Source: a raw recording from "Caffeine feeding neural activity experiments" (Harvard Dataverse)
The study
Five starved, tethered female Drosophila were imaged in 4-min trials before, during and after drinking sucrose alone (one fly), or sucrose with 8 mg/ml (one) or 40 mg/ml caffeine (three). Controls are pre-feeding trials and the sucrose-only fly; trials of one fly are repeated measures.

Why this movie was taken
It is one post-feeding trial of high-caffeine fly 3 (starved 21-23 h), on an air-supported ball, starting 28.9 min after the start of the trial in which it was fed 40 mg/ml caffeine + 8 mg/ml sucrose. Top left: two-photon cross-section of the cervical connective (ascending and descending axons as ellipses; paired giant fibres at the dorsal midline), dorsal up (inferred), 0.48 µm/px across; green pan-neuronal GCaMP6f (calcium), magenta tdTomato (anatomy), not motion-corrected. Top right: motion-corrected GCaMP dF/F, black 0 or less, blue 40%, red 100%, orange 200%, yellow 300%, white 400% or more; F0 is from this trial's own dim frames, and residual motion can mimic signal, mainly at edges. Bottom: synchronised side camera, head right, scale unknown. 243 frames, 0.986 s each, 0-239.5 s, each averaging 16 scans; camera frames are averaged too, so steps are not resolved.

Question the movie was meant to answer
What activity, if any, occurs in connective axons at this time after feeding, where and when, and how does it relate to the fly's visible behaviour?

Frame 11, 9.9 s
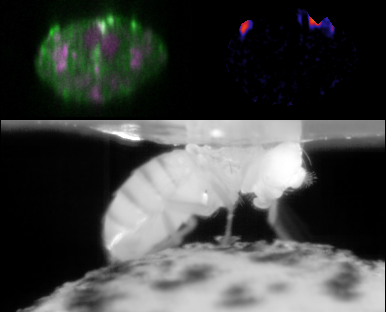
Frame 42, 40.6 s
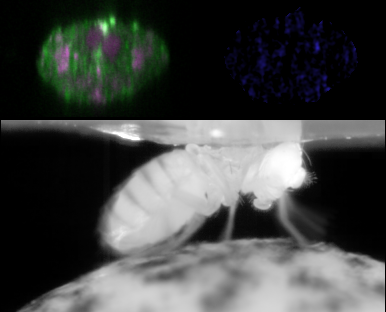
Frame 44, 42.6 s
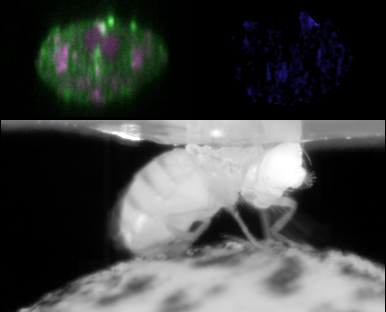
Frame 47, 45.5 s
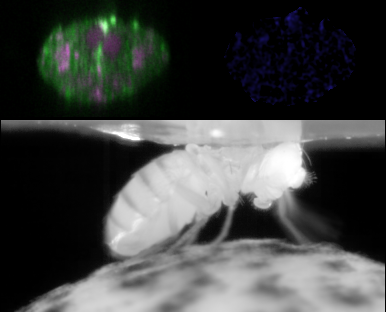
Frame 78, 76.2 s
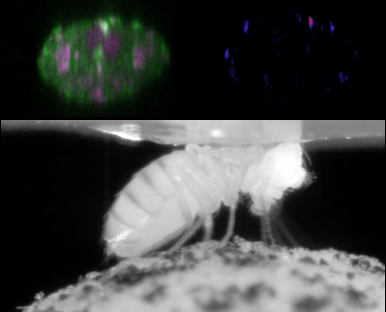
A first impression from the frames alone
Stereotyped bilateral dorsal-margin flashes often pair with mouthpart protrusion. The same sites flash for about one or two frames at 9.9, 21.8, 75.2, 157.4, 180.1, 235.5 and 239.5 s, far above the rest of the connective, and several coincide with a lobe dropping beneath the head. The notes report raw GCaMP rising far more than tdTomato, with sharp profiles at 21.8, 180.1 and 235.5 s. Ascending axons active with proboscis extension are known from other work (PMC10076225), but whether they run here is unknown. The pairing fails at 9.9 and 21.8 s, and at 213.8 s protrusion came without a flash, so internal pharyngeal or neck movement could be the real correlate.

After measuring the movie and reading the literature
Brief synchronised nerve-fibre flashes, loosely tied to mouthparts
In one fly, the same few spots along the upper edge of the neck nerve bundle repeatedly lit up together for about a second (7 times in this recording, also before caffeine feeding); 4 of the 7 flashes came as the mouthparts were pushed out, but 3 did not, and two other recordings of this fly did not clearly repeat the link.

A small group of spots along the dorsal edge of this fly's neck connective lights up as a unit: seven clear events in 243 frames, each one or two frames long. Three sites give closely matching traces (r 0.82-0.91), unrelated to the rest of the connective. They form a near-symmetric lateral pair and two spots near the midline.

The events are most likely calcium. In the raw channel, registered on tdTomato, GCaMP at the left site rises by 47-154% in all seven while tdTomato rises by 3-26%; tissue displacement does not predict them. The right site is weaker, and in frame 243 tdTomato rose more there than GCaMP. Frame 239 matches the template no better than the top 5% of frames. No calcium-insensitive control exists. Averaging 16 scans hides firing order, so 'together' means within a second, but processing of dF/F alone did not create the rise.

Caffeine is not required: the pattern occurs in the same fly before feeding (four clear events, map r 0.92) and 19 min after (13 events, r 0.94). That is three trials of one fly. Two other flies could not be judged.

The mouthpart link holds here only in part. Four of seven flashes fall within a frame of extension onset against 0.75 expected (p 0.008), but three show no visible extension, and five of nine onsets lack a clear flash. Elsewhere it was near chance: 2 of 8 unfed, 5 of 13 at 19 min. The unfed test is weak because forelegs cross the measured zone. Evidence on the other side: the mouthparts are the strongest camera correlate here, one of four measures was positive at 19 min, and a blurred lobe precedes one unfed event. By eye, and not blind, other unfed flashes accompany planted straight legs with waving forelegs, or vigorous leg movement.

Proboscis-extension ascending neurons fit poorly: they ramp and integrate over more than 10 s (PMC10076225), while these flashes ignore the 10-s count. The nearest known result is the dorsal moonwalker ascending pair, left-right r 0.96, active when flies push on the ball with six legs (PMC6197219). That identity is untested; about four sites flash here, and pushing was not measured. Swallowing is also not excluded.

The source paper's text, as read, describes walking fluctuations and late waves, not these flashes; its figures were unavailable.

Verdict: flashes confirmed, proboscis reading only partly supported, cause and cell identity untested, one fly. What is new beyond the known dorsal pair is the multi-site grouping and its loose tie to mouthpart extension.

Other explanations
1) Proboscis motor signal, or an internal act such as swallowing. For: this movie, 4 of 7 (p 0.008), r 0.35; weak rise measure in the 19-min trial. Against: 3 of 7 flashes without visible extension; 5 of 9 onsets without a flash; other trials near chance (2 of 8, 5 of 13). Internal movement cannot be seen. About 0.3.
2) PE-ANs (PMC10076225). Against: these ramp over trains and integrate more than 10 s; flashes last 1-2 frames and do not follow the 10-s count (r 0.06, -0.04; p 0.28, 0.67). About 0.05.
3) Residual motion, mask edge or focus artefact. For: sites at the mask edge; small tdTomato rises; frame 243 at R; tissue position correlates with flashes in the unfed trial (r 0.26, 0.35; p 0.018, 0.004). Against: GCaMP rises well above tdTomato at L and M, no displacement correlate, compact spot at L. No calcium-insensitive green control. About 0.08.
4) Onset of the caffeine waves: present unfed, brief, no spread. About 0.02.
5) Foreleg or head-grooming signal: unfed r 0.39, p 0.004; here 0.16, p 0.049; 19 min -0.03. Could be part of a broader state. About 0.15.

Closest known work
Nearest: PMC6197219 (opened): dMANs, a dorsal pair of connective axons, left-right r 0.96, transient events linked to six-leg pushing on the ball. Same: dorsal, bilateral, discrete events in the thoracic connective. Differs: two labelled axons versus about four sites; no proboscis link; pushing not measured here. Left as new: only the multi-site grouping and its loose proboscis association, in one fly.
PMC10076225 (opened by passages): ascending neurons encode states including proboscis extension; PE-ANs ramp and integrate over more than 10 s, which these flashes do not.
PMC9411199 (opened): source; waves and walking fluctuations, not these flashes in the parts read.

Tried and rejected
Head displacement: r 0.00, 0.09, -0.07; shifts only 0-0.25 px at events, so small or out-of-plane neck movement is not excluded. Abdomen, ball and mid-leg measures: no consistent relation; abdomen area borderline here (r 0.15, p 0.049) and absent elsewhere. Tissue position: unfed trial only. 10-s extension count: none. Rhythm at 19 min: intervals 7-38 s, CV 0.44, not convincing. Vertical pushing not measured. Many behaviour measures were tried without multiple-test correction.
Processing: each frame averages 16 scans, so synchrony is known only to about 1 s, firing order is lost and brief extensions may blur out. F0 from dim frames inflates dF/F, and the mask clips the midline site; but L and M also rise in the uncorrected GCaMP channel, so dF/F processing alone did not create them.

